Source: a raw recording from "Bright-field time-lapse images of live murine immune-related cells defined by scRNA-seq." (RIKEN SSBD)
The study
The depositors filmed single live mouse cells in bright field, isolated each with an automated cell picker, and assigned its type by single-cell RNA sequencing. One set covers three cell lines (T cell, leukemia, hematopoietic progenitor); the other covers primary peripheral blood mononuclear cells (CD4+ T, CD8+ T and B cells).

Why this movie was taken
It is one of many in a collection pairing live-cell images with sequencing-defined types, not chosen for any event. It follows one primary CD4+ T cell; any other cell in view is of unknown type. Greyscale transmitted light (Nikon Ti2-E, 20x), one focal plane, no reporter; brightness is optical contrast and depends on focus. 30 frames, 1 min apart, 0 to 29 min. The field is a 32 x 32 µm crop, enlarged 4x (bicubic) to 0.08 µm per pixel; true sampling is 0.32 µm. Contrast is fixed; no frames were dropped or averaged. The crop appears to be re-centred on the cell in each frame (inferred), so travel cannot be read from position, and neighbours or debris may shift with the crop. No treatment, stimulus or control is recorded; medium, temperature and substrate are unknown.

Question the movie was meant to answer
How do the shape, outline and visible texture of a live primary CD4+ T cell look, and do they change, over 29 minutes?

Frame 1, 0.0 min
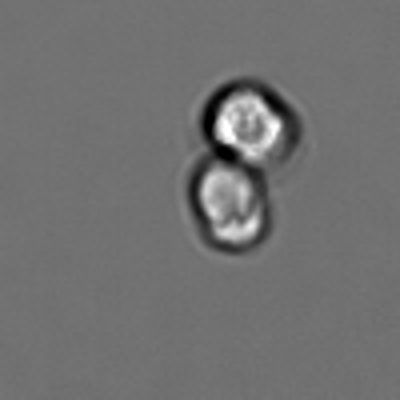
A resting CD4+ T cell is a small lymphocyte, with a large nucleus wrapped in a thin shell of cytoplasm. Its shape is set by cortical actin under the membrane, myosin II that tenses this cortex, and microtubules radiating from the centrosome. In other work, naive T cells stay nearly round until chemokine or adhesion signals polarise them. Actin then pushes out a front, while myosin contracts the rear into a uropod and the stiff nucleus deforms to follow. This movie tests how much a primary cell reshapes over half an hour with no recorded stimulus; without a reporter, only outline and refractive texture speak to that.

Two lymphocyte-sized cells, each roughly 6 to 8 µm across, start out touching. The one nearer the centre is probably the CD4+ T cell, though the frame cannot prove it; its partner's type is unknown. The likely T cell is already elongated, with a slight waist and a jagged internal boundary separating a rounded body, probably mostly nucleus, from a cap at the pole away from the contact, perhaps organelle-rich cytoplasm. The partner is rounder, with a blunt bulge on one side. Both outlines are smooth and intact, without obvious blebbing. Contact alone does not show adhesion or a synapse, and sister cells after division cannot be excluded.

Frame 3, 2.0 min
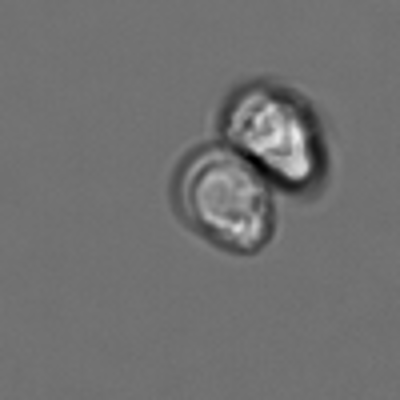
Both cells reshape within two minutes, so neither behaves like a quiescent round lymphocyte. The likely CD4+ T cell pushes out a thin crescent of low-contrast cytoplasm from the flank beside the contact, on the side turned away from its granular cap. It is faint at 1 min and about 2 µm deep at 2 min, while the cell widens from roughly 6 to 8 µm. Its edge is already a smooth circular arc, about 7 µm across if completed. That suits membrane lifting off its cortex under internal pressure at least as well as branched actin building a lamella, whose edge is usually less regular. The rounded, probably nuclear body stays behind it, and the granular cap persists at the far, now narrower pole. The layout resembles front-rear polarity with organelles rearward, but does not prove a uropod or migration.

The partner first shows thin margins on two sides, then draws out into a wedge, with its internal texture rearranged. Its side flattens against the T cell and the contact lengthens, which could reflect adhesion or simply two deforming cells pressing together. Focus shifts could exaggerate the thin rims, but not the outline changes.

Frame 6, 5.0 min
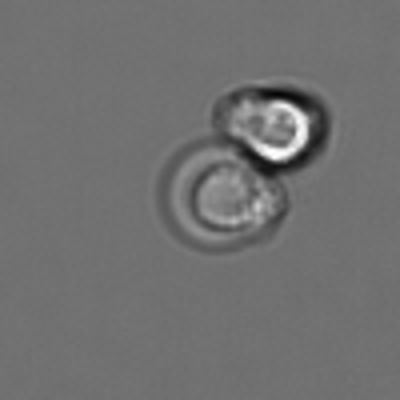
The likely CD4+ T cell keeps enlarging its clear crescent while its granular contents turn around the nucleus. The crescent deepens steadily from about 2 to 3 µm and by 5 min sweeps around much of the rounded, probably nuclear body, bringing the cell to about 10 µm across. Its edge stays a near-perfect circular arc as it grows, from about 7 to 9 µm in diameter. A slow, sustained inflation of membrane by internal pressure explains this more simply than an actin-driven lamella, although a smoothly spreading cell is not excluded. It lasts too long for a brief bleb, and migration remains unreadable in the re-centred crop.

The granular cap swings roughly 45° around the nucleus over these three minutes and comes to sit beside the partner, which itself hardly changes bearing. The cell's contents, or the whole T cell, are therefore turning; organelle recruitment to the contact, as at a synapse, is possible but unproven.

The partner's wedge was transient: it rounds, shows a small side bulge at 3 min that is gone at 4, then bulges again there with granular contents. Its high contrast suggests a thicker, less spread cell with fluctuating cortical tension. The cells remain touching.

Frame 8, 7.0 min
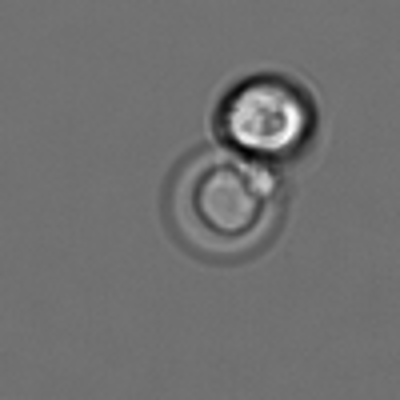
The likely CD4+ T cell changes from one-sided expansion to a nearly radial "fried-egg" shape. Its thin margin reaches around the formerly angular side by 7 min and is still growing, though more slowly: the circle traced by its rim widens from about 8.8 to 9.5 µm, or about 10 to 11 µm to its outer edge. This weakens any front-rear reading. Actin-driven flattening could produce it, but so smooth and circular an edge, without visible ruffles, favours osmotic swelling or membrane ballooning; defocus may add to the ring.

The granular cap contracts into a compact cluster of about 2 µm, set in a notch of the now sharply outlined, probably nuclear body. It has turned another 40° or so in the same sense as before, and now faces the partner. In other lymphocytes, the centrosome and Golgi often occupy such a nuclear indentation, so microtubule-based gathering is possible. The position near the contact still does not establish a synapse.

The partner withdraws its granular bulge, leaving a small point at 6 min and a nearly round cell at 7, probably through cortical contraction. The cells still appear to touch.

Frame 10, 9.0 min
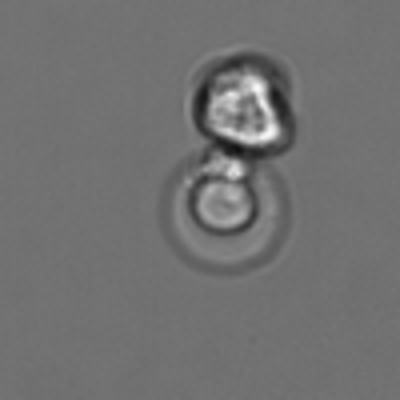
The likely CD4+ T cell keeps its expanded, circular outline while its contents rearrange inside it. Its margin stays about 10 to 11 µm across and shows no ruffles. The probable nucleus rounds up, losing its notch, and the clear zone opposite the partner deepens from roughly 2.5 to over 3 µm. A smooth shell around a compact body increasingly favours ballooning membrane, from osmotic stress or early injury, over active spreading, but bright field cannot show whether the membrane leaks.

The granular cluster swings around the nucleus, mostly between 8 and 9 min, and now lies between nucleus and partner. The partner also shifts around the T cell, but less, so the cluster has come into line with the contact. Centrosome-led organelle movement could do this, as could pulling by an attached partner or displacement by swelling.

The partner breaks its roundness with a broad side protrusion at 8 min, then pulls it in and becomes wedge-shaped by 9, so its cortex is still active. Damage by the partner is conceivable, but nothing here demonstrates killing.

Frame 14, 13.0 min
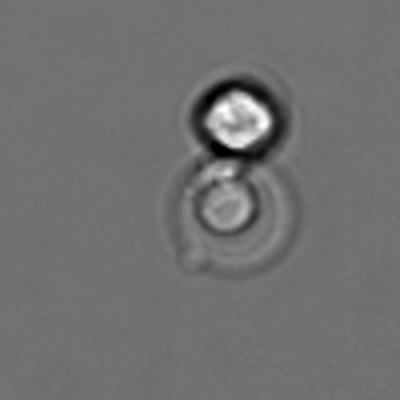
The likely CD4+ T cell has stopped reshaping and looks passively distended. Its shell stays smooth, at about 10 to 11 µm across, around a compact, probable nucleus. Four more minutes without ruffling or retraction favour ballooned membrane over active spreading, though cortical tension could also hold a steady edge. A bump of about 1.5 µm appears on the rim opposite the partner at 10 min and shifts along it, so it could be a small bleb, a vesicle or attached debris. The rim's persistence argues against outright rupture but cannot exclude small leaks.

The partner remains vigorously motile. It stretches to roughly 11 µm by 11 min, with two projections flanking a notch, probably actin-driven. By 12 min it has pulled them in, and by 13 it is compact, consistent with myosin contraction. The granular cluster stays at the contact throughout, flattening slightly against the nucleus. Swelling-driven confinement or adhesion could keep it there; a synapse remains unproven.

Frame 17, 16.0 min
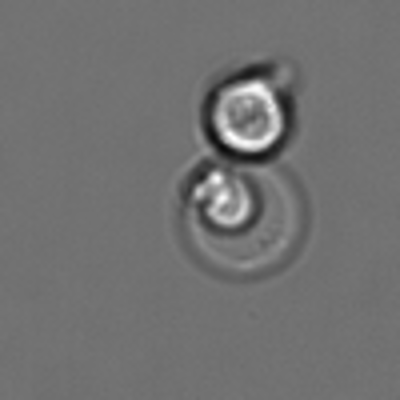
The likely CD4+ T cell's contents rearrange inside an unchanged shell, so the ballooned cell is not mechanically frozen. The outline stays smooth at about 11 µm, but the granular cluster begins to slide off the contact at 15 min and by 16 min has swung roughly 40° around the probable nucleus, in the same sense as its earlier turn. There it resolves into bright clumps at a notch, against a dark, angular patch of rim. The partner does not move round with it, which weakens the synapse and contact-pulling readings. Residual cytoskeletal pulling or loose contents turning in a fluid-filled space could explain it. The sharper texture may partly be focus, so it does not establish nuclear condensation.

The rim bump slides to the pole opposite the partner by 15 min, then disappears. Fine granules appear just inside the shell farther along the same path, perhaps the same material, which would fit a mobile vesicle or debris better than a fixed bleb.

The partner broadens into a wedge at 14 to 15 min, then rounds with a small knob on its far side, still remodelling its cortex.

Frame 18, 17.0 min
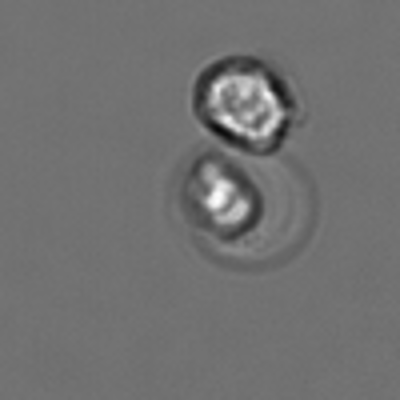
The likely CD4+ T cell's contents draw into one compact oval inside the still-smooth shell. The probable nucleus and granular clumps, distinct at 16 min, now share a continuous dark boundary about 6 to 7 µm across, with a bright bar beside a nuclear crescent. The oval also lies farther to one side, nearly 2 µm off the shell's centre. At close to the cell's starting size, this body may be nucleus plus condensed cytoplasm within a giant membrane bleb; the earlier "nucleus" label may therefore be too narrow. Osmotic or injury-related detachment of membrane from cortex would fit, as would residual cortical contraction around the organelles. The shell looks fainter but has not widened, so there is no further swelling; the blurred clumps suggest a focus change, and nuclear condensation is not established.

The partner loses its round outline within a minute, becoming angular with a flattened side along the T cell. Its distal knob is gone, and a faint thin projection appears farther round its side, either the same protrusion displaced or a new one. Its cortex remains active, and the cells still abut.

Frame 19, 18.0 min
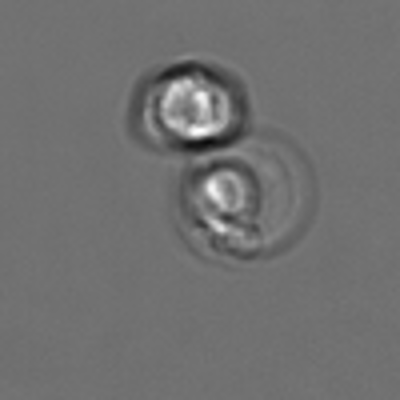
The likely CD4+ T cell's compact core comes apart again inside an unchanged shell about 11 µm across. A rounded body, probably nucleus with some cytoplasm, stays off-centre near the partner. Granular, folded material about 4 µm long now lies separately beside it, on the side facing away from the partner and just inside the shell. The single oval at 17 min was therefore probably clumps overlapping the nucleus in projection, not lasting condensation. Loose organelles turning in a fluid-filled space, or residual cytoskeletal pulling, could separate them; fragmentation, as in apoptosis, is possible but not shown, since the outer rim remains smooth and unbroken.

The partner moves about 30° around the T cell in this minute and widens to between 9 and 10 µm. Thin margins extend from both flanks, broader on the side toward which it has moved, consistent with actin-driven crawling along its neighbour. The granular material lies away from the contact, further weakening the synapse reading.

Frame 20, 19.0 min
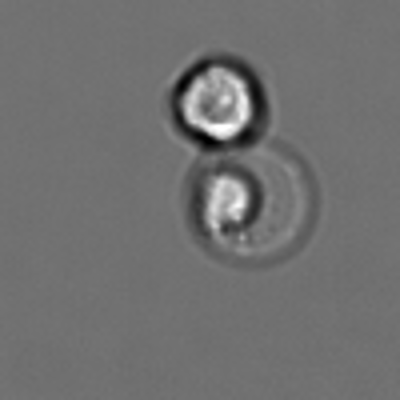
The partner abandons its spreading and rounds up within a minute. It pulls in both thin margins, shrinking from nearly 10 to about 8 µm across inside a thick, high-contrast rim, as expected if myosin contracts the cortex and the cell stands taller, though focus may add contrast. It also shifts roughly 15 to 20° back around the T cell, away from its formerly broader margin. That makes the earlier crawling look more like transient probing than sustained travel.

The likely CD4+ T cell keeps its smooth 11 µm shell while its contents regroup. Most of the folded material has drawn in against the core, leaving an elongated, notched body about 2 µm off-centre, with a short tail on the side where that material lay and a few fine granules near the shell. The clumps probably now overlap the nucleus in projection rather than having dispersed. Such regrouping fits loose contents moving in fluid, or residual cytoskeletal pulling, better than progressive fragmentation; the clearer rim may be focus, so stiffening or rupture cannot be inferred.

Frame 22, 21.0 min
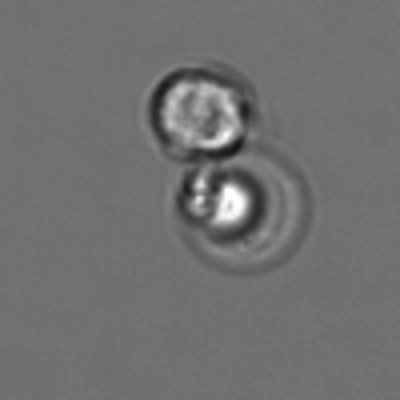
The likely CD4+ T cell's contents regroup again inside an unchanged, smooth shell of about 11 µm. The core is indented at 20 min; by 21 min it has resolved into a compact, rounded body, probably the nucleus, beside a separate granular cluster about 3 µm long. From 19 to 21 min the granular material turns back some 60 to 90° around the nucleus, reversing the sense it kept until 18 min, and so comes nearer the partner. Its return without lasting dispersal fits mobile organelles, carried by fluid or residual cytoskeletal pulling, better than progressive fragmentation. Renewed proximity does not revive the synapse reading, since contact has not held the cluster before. The nucleus brightens strongly while the shell's rim keeps its contrast, so a change in the nucleus's height, tilt or density is likelier than a focus shift of the whole field; chromatin condensation is possible but not shown.

The partner loosens its rounded state. It becomes angular at 20 min, then by 21 shows a thin distal margin and a small, pale bulge near the contact, with a weaker rim and mottled interior. Renewed actin-driven spreading after contraction would explain this, showing that its cortex remains active while the T cell's outer membrane stays passive.

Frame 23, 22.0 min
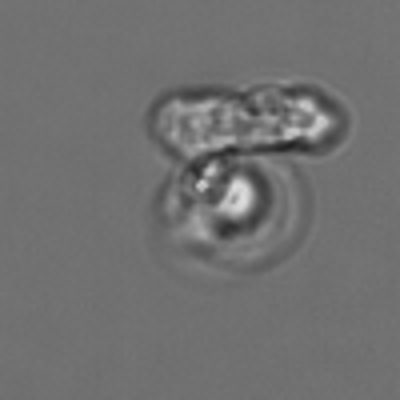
The partner abruptly polarises, doubling its length from about 8 to 16 µm in one minute while narrowing to 5 or 6 µm. The end nearer the granular cluster stays in place as the other advances along the likely CD4+ T cell's flank, so it probably stretches by actin-driven protrusion with myosin squeezing behind. That speed is plausible for lymphocyte amoeboid motility. A small rounded swelling midway could be a bleb; a newly arrived third cell abutting it end to end is possible, though the continuous long edge favours one cell.

The likely CD4+ T cell's shell also changes, bulging on the cluster's side, away from the partner's advancing end, so its span grows to about 13 µm. The core's dark boundary opens toward this faint lobe, with pale material between them. Further membrane detachment could let fluid enter, as could pressure from the overlapping partner. The earlier picture of a fixed shell no longer holds, but rupture or killing is not shown.

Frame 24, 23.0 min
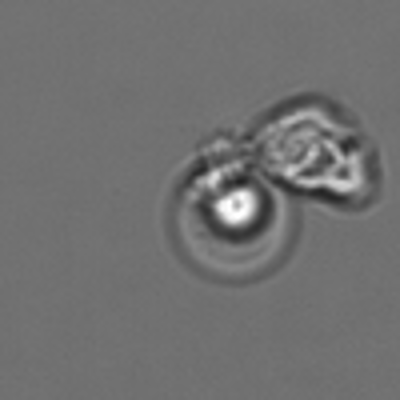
The partner completes a crawling step alongside the likely CD4+ T cell, protruding first and retracting second. After stretching at 22 min, it now pulls its rear forward about 8 µm relative to the T cell's core while its front gains another 4 to 5 µm. That shortens it to about 11 µm and carries its bulk roughly 50° around its neighbour. Myosin contraction at the rear probably drives this. With no second body left behind, one stretched cell is likelier than a third arrival. Its folded interior may reflect a nucleus and membrane still crumpled by contraction.

The T cell's off-centre core turns within the shell in the same direction by a similar amount, so the partner may have dragged or rolled its neighbour as well as crawling over it. The shell springs back to a smooth circle of about 11 µm, and the core boundary closes. The lobe at 22 min was therefore probably temporary deformation under the partner rather than lasting detachment. Granules form a band about 5 µm long where the partner had lain; its outer part lies beyond the shell and is probably the partner's trailing tail, the inner part T-cell organelles. The bright, round nucleus fits condensation, but its height or tilt in the cell could produce it too.

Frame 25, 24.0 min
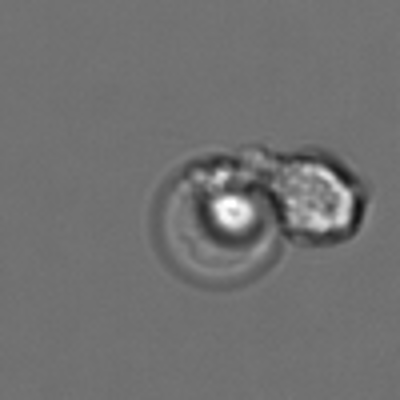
The partner moves from the protrusive to the contractile half of its cycle. It pulls in its broad thin margins and shortens from about 10–11 to 8 µm, while its folded interior becomes an evenly mottled texture inside a thick rim. Myosin squeezing the cortex would round and thicken the cell this way, though focus may add contrast. It still advances about 25° in the same direction around the likely CD4+ T cell, unlike the partial reversal at 19 min.

The granular band now separates into two parts. The outer material shifts about 3 µm toward the partner and joins its rear, so it is probably a retracting tail or adhesive tether. The inner clumps stay beside the nucleus and are probably the T cell's own organelles.

The T cell's shell remains smooth at about 11 µm, but the core's dark boundary opens on the partner's side, perhaps where that cell presses on or overlaps it. The bright nucleus barely changes, so there is no new evidence of condensation or rupture.

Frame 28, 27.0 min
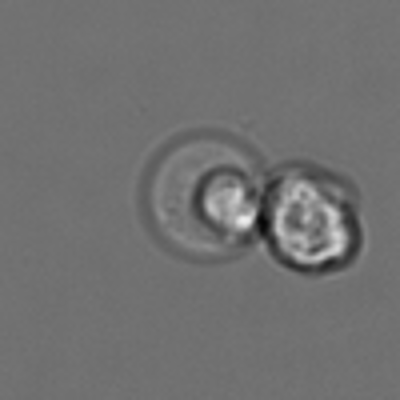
The likely CD4+ T cell's contents turn again and settle against the contact, inside an unchanged, smooth shell of about 11 µm. The granular clumps stay on one side of the nucleus through 25 min, reach the partner's side by 26, and by 27 have swung about 150° in all. The core is now about 5 µm across and lies off-centre beside the partner, with a wide clear space opposite; its off-centre position has itself turned by some 55° in the same direction. Clumps and core both turn with the partner but farther, so simple towing cannot explain it; rolling of the T cell gains support, though fluid-borne turning or residual cytoskeletal pulling could contribute. The nucleus's brightness fades to a mottled texture after 25 min while the shell's rim keeps its contrast, which favours a change in its height or orientation over lasting condensation.

The partner advances only about 25 to 30° around its neighbour in three minutes. Its tail or tether shortens and is no longer distinct by 26 min, as it becomes angular with a blunt leading tip. It then rounds up to 8 to 9 µm, keeping a thin margin on its trailing, outer flank, so protrusion and contraction continue without another large step.

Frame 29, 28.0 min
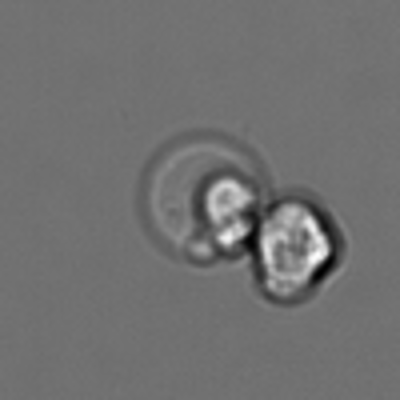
The likely CD4+ T cell's contents separate again beside the contact, and its smooth shell is locally disturbed for the first time since its bulge at 22 min. A rounded, probably nuclear body remains off-centre, while the bright clumps draw out into a bar about 2 to 3 µm long, divided from it by a dark cleft. They turn roughly 40° around it, again in the partner's direction. A new pale lobe, about 2 µm wide, sits farther along at the rim, where the circular edge becomes scalloped but bulges outward by only about half a micrometre. Lying mostly inside the shell, it is probably displaced cytoplasm or a vesicle pressed against the membrane, though a small bleb or a partner process beneath the cell remains possible. Local membrane failure is not shown, and the rest of the shell stays smooth at about 11 µm. Reversible separation at 18 min argues against calling this fragmentation.

The partner advances about 20° around the T cell, narrowing from 8 to 7 µm. Its trailing thin margin is largely withdrawn and a granular, blunt lobe extends ahead, consistent with actin protrusion coupled to myosin contraction.

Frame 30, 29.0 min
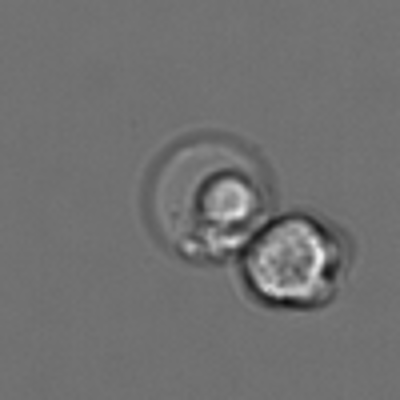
The likely CD4+ T cell's organelles spread out beside the nucleus without breaking through its shell. The nuclear body stays put and becomes rounder, while the bar-shaped clumps and the rim lobe now form a broken granular band about 5 to 6 µm long between nucleus and rim. The lobe has become a compact granule about 1 µm farther along, so displaced cytoplasm or a vesicle is now likelier than a bleb. The shell remains about 11 µm across; nothing shows lasting rupture or fragmentation.

The partner draws in its leading lobe and rounds to 7 to 8 µm, probably through myosin contraction, advancing only about 10°. Small distal bulges flanking a notch show that its cortex remains active.

Across the movie, the likely T cell lost its compact shape within about 7 minutes and mostly kept a distended shell. Its contents did not shuffle at random: the granular material turned most of a circle one way by 18 min, then most of a circle back, the return accompanying the partner's own movement. Swelling or injury fits better than migration, but membrane integrity and cause remain untested.

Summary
A lymphocyte's outline reflects actin protrusion, myosin contraction of the cortex and how firmly membrane is held to that cortex. These two touching cells diverged. The likely CD4+ T cell began compact, about 6 by 8 µm (0 min), and pushed out a thin crescent (1–5 min) whose edge was a smooth circular arc from the start. By 7 min this had become a nearly circular shell, 10–11 µm across, around a probable nucleus and organelle cluster. The shell lasted to 29 min, apart from a brief bulge at 22 min and a slight rim disturbance at 28 min. Inside it, the granular material turned most of a circle one way by 18 min and most of a circle back by 29. Circular growth without ruffles makes swelling or membrane detachment likelier than active spreading.

The partner, of unknown type, kept protruding and rounding. It stretched to about 16 µm at 22 min, retracted its rear at 23 min, then shifted farther round the pair to 29 min, probably using actin protrusion and myosin contraction. No frame establishes rupture, killing or a synapse.

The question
Yes, outline and texture change, but the movie answers only partly, because this cell may not be healthy. The cell goes from a smooth, slightly waisted oval (0 min) to a faint circular shell around a compact core (7–9 min), then mostly holds that outline. Its organelle cluster is compact at 9 min, folded beside the core at 18, banded at 23 and 29. The nucleus brightens from 19 to 25 min while the shell's rim keeps its contrast, so its height, tilt or density probably changed rather than the focus of the whole field. Identity is inferred, but the crop holds this cell's core nearly still while the partner wanders. Three other CD4+ T cells, a CD8+ T cell and a B cell from the same collection formed no such shell, so ballooning is not usual here, though these are not matched controls. Cell height and membrane integrity are unmeasured.

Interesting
1. One cell balloons while its partner stays compact and active (1–29 min). A uniform osmotic shock alone would not easily explain this, so local injury or weak membrane–cortex attachment is plausible; in stem cells, firmer attachment makes osmotic blebs rarer (PMC4255193). Moderate confidence. Test with a membrane-impermeant DNA dye, annexin V, and membrane and actin reporters in three dimensions.

2. The partner's bearing from the T cell changes by about 160° between 18 and 29 min, but the T cell's off-centre core turns some 180° in the same direction and stays on the partner's side. The partner may drag or roll its neighbour, or the pair may tumble together, rather than one cell simply crawling round a stationary one. The turning is clear; the mechanism is uncertain. Test with uncropped tracking, a surface mark on the T cell and integrin blockade.

3. The T cell's organelle clumps turn around the nucleus one way while the partner's bearing changes little (0–16 min), and reverse after 18 min, finally turning about twice as far as the partner. Rolling alone therefore does not explain both phases; loose contents in fluid or residual microtubule pulling may contribute. Low confidence in mechanism. Test with nuclear, centrosome and surface labels, with and without nocodazole.

